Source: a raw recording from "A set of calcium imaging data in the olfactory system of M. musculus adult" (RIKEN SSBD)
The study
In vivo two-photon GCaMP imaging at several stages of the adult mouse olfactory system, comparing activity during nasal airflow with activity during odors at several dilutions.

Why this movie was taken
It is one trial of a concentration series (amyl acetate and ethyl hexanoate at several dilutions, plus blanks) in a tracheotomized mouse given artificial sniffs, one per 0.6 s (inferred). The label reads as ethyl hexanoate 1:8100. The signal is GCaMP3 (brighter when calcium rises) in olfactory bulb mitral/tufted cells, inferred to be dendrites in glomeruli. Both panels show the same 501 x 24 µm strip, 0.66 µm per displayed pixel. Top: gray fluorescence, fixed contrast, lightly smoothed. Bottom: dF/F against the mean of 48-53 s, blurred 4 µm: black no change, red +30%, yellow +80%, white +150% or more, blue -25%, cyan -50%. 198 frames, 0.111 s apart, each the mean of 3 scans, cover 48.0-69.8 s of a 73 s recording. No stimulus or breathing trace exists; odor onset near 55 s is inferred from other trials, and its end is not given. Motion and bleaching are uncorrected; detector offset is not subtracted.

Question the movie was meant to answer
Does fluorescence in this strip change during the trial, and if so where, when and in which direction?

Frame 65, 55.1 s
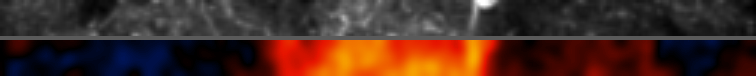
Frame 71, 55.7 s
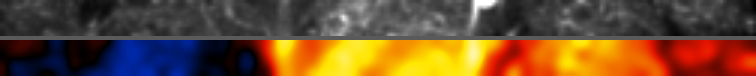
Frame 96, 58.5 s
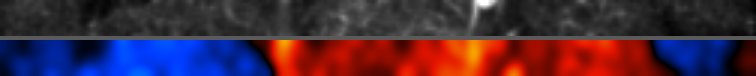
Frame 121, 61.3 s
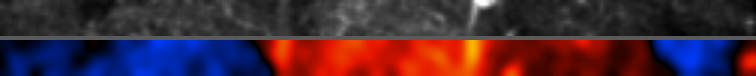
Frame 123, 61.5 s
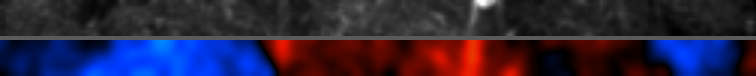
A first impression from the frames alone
Two processes share the odor response but only one shows a strong aftereffect. During the odor both processes exceed the surrounding tufts and adapt less. After about 62 s the one joined to the bright cell body remains raised and beats between about +20 and +50%, while the one facing the large glomerulus drops to about the level of the surrounding tissue. If they serve the same glomerulus, the strong aftereffect would belong to one cell rather than to all the output of that glomerulus, for example through intrinsic persistent firing or different inhibition (inference). Caution: the slow sideways drift of about 0.5 µm occurs just before the raised level appears, with a paired loss beside the cell body at 62.3-63.5 s, so part of the steady offset could be displacement of a bright fibre. The sniff-locked swing is harder to explain that way.

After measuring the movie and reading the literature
One of two fibres re-brightens after the odor
Two thin nerve-cell fibres beside one odor-responsive unit of a mouse's smell centre both brighten during an odor; afterwards only one brightens a second time, and the unit next to it also brightens again, more weakly, so the aftereffect is not private to one cell.

What cannot be tested comes first: neither process can be assigned to a glomerulus, axial motion cannot be measured in one plane, and there is one animal and one trial per condition.

The observation holds. After undoing the gamma, registering and tracing each process, both rise during ethyl hexanoate 1:8100 and keep 69% of their peak, against 44% in the middle glomerulus. After 64 s the right process is above its pre-odor range in 9 of 9 sniff cycles, the left in 0 of 9. Its sniff-locked swing is as large after the odor as during it (13.4 and 12.5, before 2.2).

The display cannot easily have made this. Averaging three scans and smoothing blur the signal but create no second rise; gamma was inverted, and the process itself, unlike the cell body, was not the clipped structure I had to exclude. The sideways drift ended by 62-63 s, with the process near baseline (21), before the rise to 42. The rise appears with 9 of 9 flank choices and unsubtracted.

The interpretation, an aftereffect belonging to one cell, is not supported in its strict form. The signal almost stops with the odor and then returns. The middle glomerulus also rises late in 4 of 4 odor trials, and not in the blank. The beats of the right process match those of this glomerulus (0.87) and the cell-body rim (0.83) better than the other glomeruli (0.61, 0.53) or the left process (0.04). 

Several measurements weaken a shared rebound. The late rise is relatively larger in the process (56% of its odor response) than in the glomerulus (about 25%). Slow correlation and sniff phase fit other glomeruli as well. The second rise occurs in 2 of 2 ethyl hexanoate and 0 of 2 amyl acetate trials, although the glomerulus doubles after amyl acetate; beats match poorly there (0.32, 0.16). I cannot say that the process falls then, since that depends on flank subtraction. The left process also returns incompletely after ethyl hexanoate 1:100 (7 of 9 cycles above range), and the right process brightens slowly by 20-30% even in the blank.

The likeliest reading is a rebound at odor offset in the glomerulus and in one neighbouring process, with the left process serving something else. Sister cells with different aftereffects remain possible. The mechanism is untested. Nearest opened work, PMC6597857, already shows diverse timing among sister cells, and PMC3578271 offset responses of single cells. What is left is one contrasting pair of processes. The probable source paper (Iwata et al. 2017, cited) could not be opened.

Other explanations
1. Sister cells of one glomerulus with different aftereffects, the first reader's conditional case in a weaker form (about 25%): for it, the larger relative rise in the process; membership of neither process is shown.
2. Intrinsic persistent firing of one cell (about 7%): against it, the near-silent gap at 62.3 s and the late rise of glomerulus and rim; a cell-specific rebound is not excluded.
3. Sideways displacement (about 3%): drift ended before the rise; similar drift in the 2 amyl acetate trials without a second rise.
4. Axial focus change (about 5%): not testable in one plane; would have to produce the beat as well.
5. Haze from the tuft (about 5%): rise holds with every flank choice and sharp 7 px width; haze does affect the amyl acetate result (see below).
6. Left process lost from focus: it is still clear late in the odor (10-14.5 in this trial and both amyl acetate trials) when half or more of the drift has happened; not fully excluded.

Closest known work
Nearest: PMC6597857 (opened at passages), artificial inhalation and two-photon imaging; sister tufted cells of one glomerulus differ in inhalation-linked timing. Same: diversity of cells at one glomerulus. Differs: single inhalations, no post-odor rebound, membership identified there and not here.
PMC3578271 (opened at passages): OFF responses of juxtaglomerular neurons. Same: offset activity of single cells near glomeruli. Differs: cell bodies, no comparison with a neighbouring process.
PMC8059884 (opened at passages): glutamate input outlasting the odor, and close match of glutamate input and mitral/tufted signal per glomerulus. Not single dendrites.
PMC5890244 (opened at passages): sister M72 cells respond diversely; first sniff only.
PMC3610170 (opened at passages): apparent offset responses from sniff bursts; steady artificial sniffs argue against that here.
PMC4219419 (opened at passages): cites distinct profiles of mitral cells of one module.
Left as new: one pair of processes with opposite post-odor behaviour, in one animal.

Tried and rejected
Phase correlation failed on a library argument and was replaced by direct normalised correlation. Area of the left process dropped: near-zero baseline on a sloping flank; its absolute net value depends on flank choice, its lack of a second rise in this trial does not. Bright cell-body core not used: up to 24% of pixels clipped. Slow correlations and sniff phase, first used as evidence for sharing, were dropped as non-specific. 'The right process decays after amyl acetate' was narrowed: with flanks subtracted it falls (22.7 to 17.6 and 22.7 to 19.9 late); with the right flank only, or unsubtracted, it is roughly flat from 62 s. No duplicated frames. Blank output of a check was truncated; the blank values come from checks.

